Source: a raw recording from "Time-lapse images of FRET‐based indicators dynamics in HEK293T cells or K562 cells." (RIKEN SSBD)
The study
The authors test FRET-based indicators of binding between cells by clustered protocadherins, adhesion proteins involved in neuronal self-recognition. Original and optimized linkers, and matched and mismatched protocadherin pairs, are compared.

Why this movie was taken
It is one of many one-minute acceptor-photobleaching recordings, here of the matched pair with optimized linkers. Two separately transfected populations of live human HEK293T cells were mixed and imaged 24 h later. One carries mouse protocadherin γB2 with the donor mTurquoise2 in EC1, the other γB2 with the acceptor Venus in EC5; both lack the intracellular domain. Top, cyan: donor (405 nm excitation). Bottom, yellow: Venus excited directly at 515 nm, not a FRET channel. Both panels show the same 27.6 x 7.2 µm field of a cell-cell contact in one confocal plane (0.046 µm per displayed pixel). There are 60 frames, about 1.03 s apart, 0 to 60.8 s. Between frames 10 (9.2 s) and 11 (10.3 s), a 515 nm pulse was aimed at an undrawn circle 2.8 µm wide, about 29% from the left and 48% from the top of each panel. Images are lightly smoothed, with fixed contrast per channel and no drift or fading correction.

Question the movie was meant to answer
Does donor signal at the targeted spot change after the bleaching pulse, and how does it compare with the rest of the contact?

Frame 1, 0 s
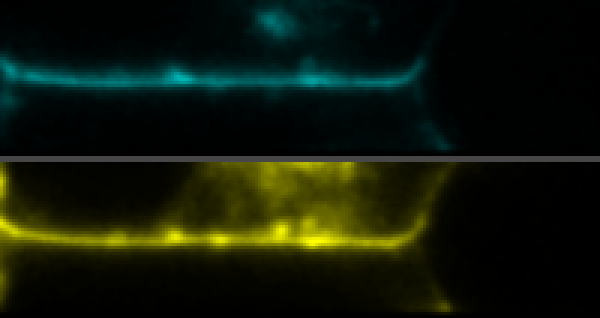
Two HEK293T cells are holding onto each other through γB2 protocadherin, which accumulates along their shared border. Structural work shows clustered protocadherins binding antiparallel in trans through EC1–EC4, so EC1 of one molecule lies near the far end of its partner's binding region. Mature contacts can also build zipper-like arrays with cis dimers. This geometry should bring mTurquoise2 in EC1 close to Venus in the partner's EC5, letting excited donor pass energy to Venus and emit less itself. Without the intracellular domain, known to promote internal retention of some protocadherins, γB2 probably reaches the surface more readily.

Before the pulse, donor and Venus form nearly coincident lines along the contact and are much weaker where the membranes diverge at its end, as expected if trans binding traps both. Brighter patches, including one in both channels at the future target, may be denser assemblies, membrane folds or vesicles. The upper cell is probably the Venus cell, given its diffuse internal Venus, likely protein in the secretory or endocytic pathway; its internal donor spot remains unexplained.

Colocalization cannot prove nanometre proximity. Destroying Venus locally tests it: if donors there are being quenched, they should brighten relative to the untouched contact.

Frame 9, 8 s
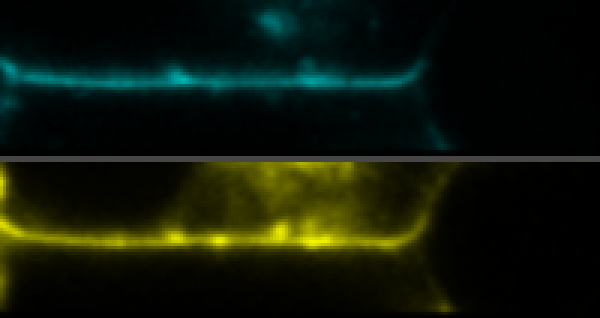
The contact holds steady over these 8 s, before the pulse. Donor and Venus keep nearly the same brightness along the shared border, and the brighter patches, including the one at the future target, stay in place. γB2 enrichment is therefore stable on this timescale, as expected of clusters tethered to partners across the gap. Steady brightness cannot show whether individual molecules are exchanging within it; how Venus behaves after bleaching will test that.

Some material probably lies outside the paired interface. One Venus patch sits just inside the upper cell with no comparably bright donor partner, while a faint donor patch persists on the lower cell's side. Both fit vesicles or membrane folds holding unpaired γB2, and support the upper cell being the Venus cell. Only the diffuse internal Venus shifts subtly, perhaps from membrane traffic.

Venus fades by about 4%, probably bleached by the imaging itself, while donor at the target creeps up by about 3%. Only a step well above that slow creep would be meaningful after the pulse.

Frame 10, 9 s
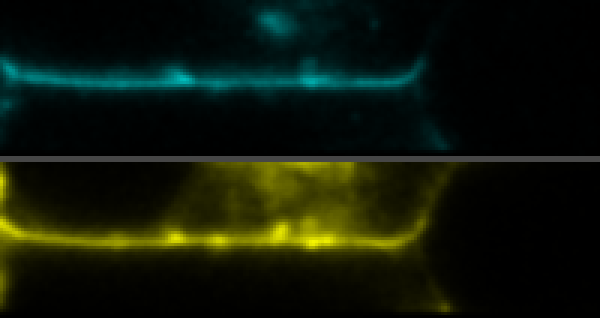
The contact did not visibly change in this last second before the pulse. γB2 carrying mTurquoise2 and γB2 carrying Venus still line the shared border together, and the patch at the target remains bright in both channels. A neighbouring Venus patch looks slightly dimmer and some donor patches slightly sharper, but these differences are no larger than the flicker expected between single frames, from photon noise or slight membrane movement, so they are no evidence of bonds forming or breaking. The diffuse Venus inside the upper cell again shifts subtly, probably through membrane traffic.

This is the final baseline. If γB2 bound across the gap holds donor and acceptor within FRET range, mTurquoise2 at the target is already partly quenched. Destroying Venus should then raise donor emission there within one frame, without γB2 having to move or unbind, while the distant contact stays level. The donor patch's own flicker sets how large that step must be to count.

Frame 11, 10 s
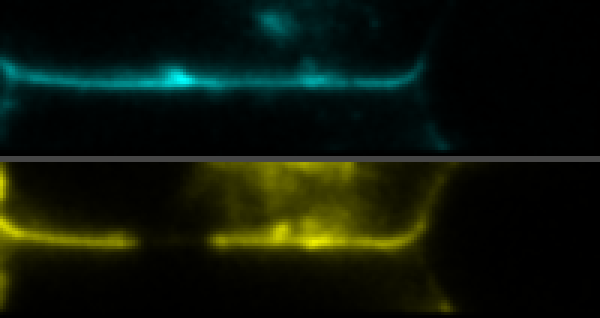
Destroying Venus has released mTurquoise2 from quenching, the response expected if γB2 molecules bound across the gap hold the two fluorophores within FRET range. Venus falls to about a tenth of its earlier level, in a gap about 3.5 µm wide, and within the same one-second interval donor at the target rises by about half, in the patch and in the thin line beside it. If all of that is lost quenching, donors there had been passing roughly a third of their energy to Venus. The rest of the contact, including the donor patch farther along, changes by no more than about 4%, so neither a general focus change nor a brighter donor channel explains the rise. The patch stays in place, arguing against donor γB2 having rushed in.

Adhesion therefore probably persists: the pulse removes the acceptor's fluorescence, not the protein. Internal Venus beside the target also faded, fitting bleaching inside the upper cell, yet donor there gained less than a third as much per unit of Venus lost. That argues against a cyan-emitting Venus product as the main source, unless surface and internal Venus convert differently. Yellow light can also brighten some cyan proteins by 10–15% (PMC3072413), too little for this step alone.

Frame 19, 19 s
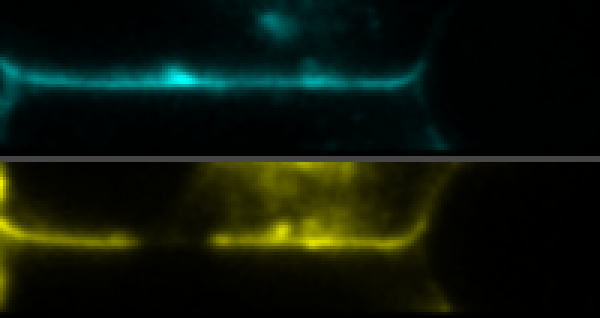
ΓB2 bound in the contact is barely exchanging over these 8 s. The Venus gap stays dark with its edges in place, and intact Venus-γB2 on either side has not visibly spread inward. A freely diffusing membrane protein, at a typical 0.1 µm²/s or so, would move about a micrometre in this time and noticeably blur those edges. Because this γB2 lacks its intracellular domain, the restraint probably comes from outside the cell, through trans bonds and perhaps cis links in a zipper-like array, although membrane crowding or folding could contribute.

Inside the upper cell, by contrast, the bleached Venus haze just above the target partly returns, regaining about a tenth of what it lost while internal Venus farther away fades. Mobile γB2 in a connected compartment such as the endoplasmic reticulum would do this, though a small focus change could contribute.

With almost no fresh acceptor arriving, mTurquoise2 at the target stays about half again as bright as before the pulse, so the step is not a one-frame flicker. Donor along the rest of the contact has crept up only about 6%. With their acceptors bleached, the target's donors can no longer report whether their bonds hold.

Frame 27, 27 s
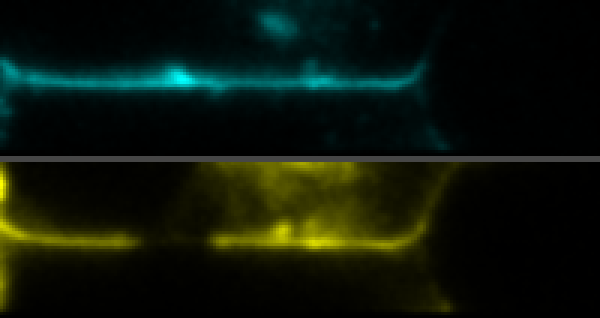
ΓB2 at the contact stays locked in place, now about 17 s after the pulse. The Venus gap is still about 3.5 µm wide and nearly dark, with edges that have not visibly crept inward. By this time a protein diffusing freely at about 0.1 µm²/s would have spread nearly 2 µm, enough to partly refill even the gap's centre, so the case for tethering is stronger than at 19 s. Trans bonds reinforced by cis contacts probably hold most molecules, although slow exchange over minutes remains possible.

mTurquoise2 at the target remains bright, with no clear slide back toward its earlier level, as expected while bleached partners are not replaced by fluorescent ones. Its patch neither spreads nor moves, so the donor cell's γB2 assembly looks stable too. A small donor bulge beside it, on the lower cell's side, becomes slightly clearer, perhaps a membrane fold or vesicle. The faint Venus haze inside the upper cell above the target has regained only slightly more, so whatever pool refilled it did so mostly in the first seconds.

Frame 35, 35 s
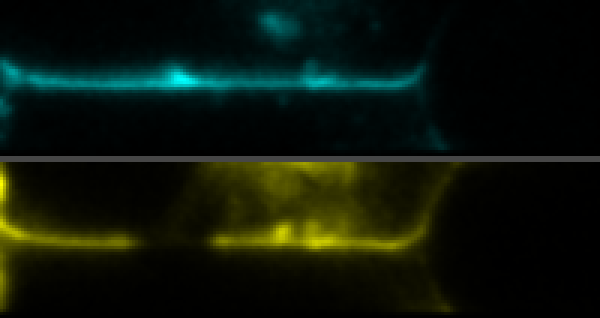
ΓB2 at the contact still shows almost no exchange, about 25 s after the pulse. The Venus gap remains dark with both edges in place, though free diffusion at about 0.1 µm²/s would by now have spread molecules roughly 2 µm, farther than from either edge to the gap's centre. This strengthens the case for tethering, probably by trans bonds and cis links.

The untouched contact is changing slowly instead. Since before the pulse its donor has climbed about 13% as its Venus faded about 19%, without any step. Gradual acceptor bleaching by the imaging light probably relieves quenching there too, because donor at the target, with little Venus left to lose, has stayed nearly flat since its jump. A slight tilt of the membrane into focus could add to it.

The lower cell's membrane seems livelier than the bonded interface. A donor bulge just beneath the contact, present from the start, resolves between about 29 and 31 s into a separate spot with no matching Venus spot. It may be a vesicle or fold carrying unpaired donor γB2; no budding is resolved. The donor bulge beside the target is fainter again, within its usual flicker.

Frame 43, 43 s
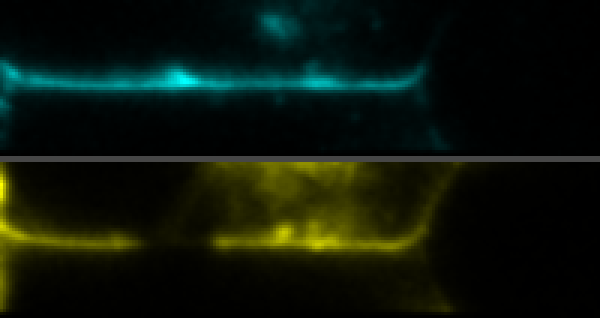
ΓB2 at the contact still is not visibly exchanging, about 33 s after the pulse. The Venus gap stays dark, and neither edge has moved inward or become clearly more blurred; any shift is about 0.1 µm, no more than the contact's own slow drift. That sets an upper limit of about 0.001 µm²/s on the effective mobility, at least a hundredfold below the free-diffusion value used earlier, as expected if most γB2 is held in trans-bonded, probably cis-linked assemblies. mTurquoise2 at the target looks slightly softer in this last frame but has brightened and dimmed throughout, so its release from quenching still appears sustained.

In the lower cell, the donor spot just under the contact persists, making it more likely a real structure than noise. It shifts by only about 0.2 µm and stays near the membrane, perhaps as a docked vesicle or fold. A fainter donor spot deeper inside, seen since the first seconds, also jitters in place; neither visibly fuses with or leaves the contact.

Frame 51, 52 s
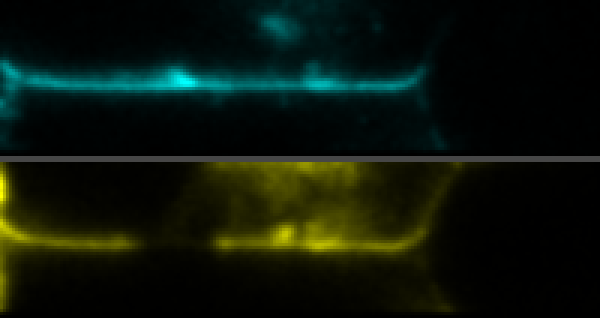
ΓB2 in the bonded interface is still essentially immobile about 42 s after the pulse. The Venus gap stays dark and both edges hold their positions. Free diffusion at about 0.1 µm²/s would by now have spread intact Venus-γB2 nearly 3 µm, largely filling the gap. Trans bonds, probably with cis links, remain the likeliest restraint, although dense membrane packing could contribute. In related γB4, molecules lacking the intracellular domain do form ordered zigzag arrays between HEK293 cells (PMC11830823).

mTurquoise2 at the target only flickers from frame to frame, with no sustained fall. Its lasting rise therefore fits donors whose bleached partners are neither replaced nor regaining fluorescence, though a stable photoproduct is still not excluded. Donor along the rest of the contact keeps creeping up, now about 16% above its level before the pulse, as Venus there keeps fading.

In the lower cell, the small donor spot under the contact shifts about 0.2 µm along the membrane early on, then stays there. That fits a tethered vesicle or membrane fold, with no visible fusion or departure.

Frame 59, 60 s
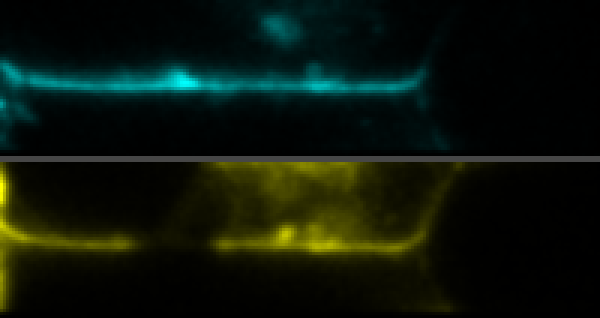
ΓB2 in the bonded interface ends the recording still locked in place, about 50 s after the pulse. The Venus gap remains dark between stable edges, and mTurquoise2 at the target stays bright, with only flicker. The donor rise there was immediate, local and lasting. The rest of the contact showed no step but a slow climb, now to nearly a fifth above its level before the pulse, while its Venus has fallen by more than a quarter. Both behaviours fit release of quenching between trans-bonded γB2 molecules, although comparison with the mismatched pair is needed to weigh a Venus photoproduct.

The clearest movement is outside that interface. At the corner nearer the target, where the lower cell meets a neighbour, a thin donor-bearing process about 1.4 µm long emerges between about 52 and 55 s from donor-rich membrane already there. Its tip then holds its position while its base swings away from the contact. It has no matching Venus, so it probably carries unpaired γB2 in a membrane fold, tubule or filopodium, of the lower cell or the neighbour. It may have extended or swung into the confocal plane. The donor spot under the contact becomes less distinct, without visible fusion.

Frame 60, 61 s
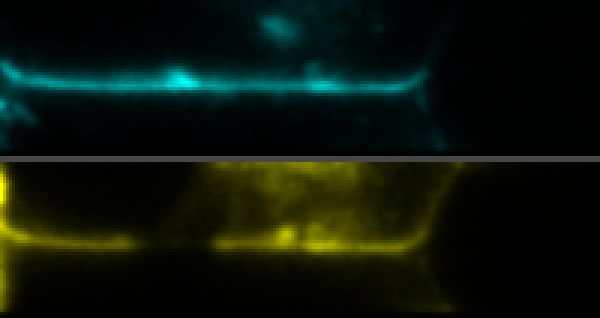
ΓB2 at the contact did not visibly change in this last second, so the recording ends, about 51 s after the pulse, with the Venus gap still dark between stable edges and mTurquoise2 at the target still bright. Donor along the untouched contact does not change in this second, though it sits nearly a fifth above where it was before the pulse, and the small shifts in internal Venus and in the faint deep donor spot of the lower cell are no larger than earlier flicker.

The tethering argument has one limit: no unpaired surface membrane was bleached, so this movie does not show how fast free γB2 moves there. Trans bonds, probably with cis links, remain the likeliest restraint, but that rests mainly on a typical diffusion value. The internal Venus that partly returned above the target is only a rough comparison, since it lies in a different compartment.

The thin donor process persists at the corner nearer the target, still without matching Venus.

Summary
Two HEK293T cells hold a stable contact where γB2 binds across the gap, probably EC1–EC4 with EC1–EC4 in antiparallel (as in crystals of mouse γB2, PMC5106212). This brings mTurquoise2 in EC1 of one cell near Venus in EC5 of the other. From 0 to 9.2 s donor and Venus lined the shared border, changing by only a few percent. By the first frame after the pulse (10.3 s), a gap about 3.5 µm wide had lost about 90% of its Venus, and donor at the target had risen by about half without its patch moving. To 60.8 s that donor stayed bright, and the Venus gap did not visibly refill. The contact γB2 was therefore nearly immobile for 50 s (at most about 0.001 µm²/s), probably through trans bonds and cis links, although no unpaired surface membrane was bleached for comparison. Outside the gap, Venus faded by more than a quarter, probably from imaging, while donor climbed slowly by nearly a fifth. The lower cell's side was livelier: a thin donor process appeared between about 52 and 55 s at the corner nearer the target.

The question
Yes. Donor at the target rises by about 53% between 9.2 and 10.3 s, as Venus there disappears, and is still 55–60% above its earlier level from 27 s to the end. The rest of the contact changes by no more than about 4% at the pulse, then creeps up to about 19%. As the two cell populations were transfected separately, this fits release of trans FRET between bound γB2, with an apparent efficiency of roughly 35%. The slow climb elsewhere is about what that efficiency predicts from the fading Venus, but other recordings of the set do not show it, so focus may contribute. It makes the late reference imperfect. The cause is only partly settled. A Venus photoproduct or donor photoactivation is not excluded without the mismatched pair, but bleached Venus inside the upper cell gave less than a third as much donor gain per unit lost. In other recordings of the set bleached to a similar depth, donor rose 27–37% with optimized linkers and 16–20% with the original ones.

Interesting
First, Venus inside the upper cell beside the target falls to about a quarter at 10 s, then regains roughly 15% of its loss by 27 s, mostly in the first seconds, while the contact gap stays dark. A mobile secretory-pathway pool could refill while bonded γB2 cannot. Confidence is moderate, since focus could contribute. Bleaching cytoplasm, unpaired membrane and contact separately would test it.

Second, a persistent donor-channel spot lies inside the apparent Venus cell. It could be donor γB2 taken up from the partner by trans-endocytosis, a lysosome autofluorescing at 405 nm, or an overlying donor cell. The spot is certain, its identity is not. Venus cells cultured alone, lysosome markers and z-stacks would separate these.

Third, the thin donor process lacks matching Venus, so it may be a filopodium or fold carrying unpaired γB2. The structure is clear, but its owner and whether it grew are uncertain. Faster z-stacks with membrane and actin markers would help.

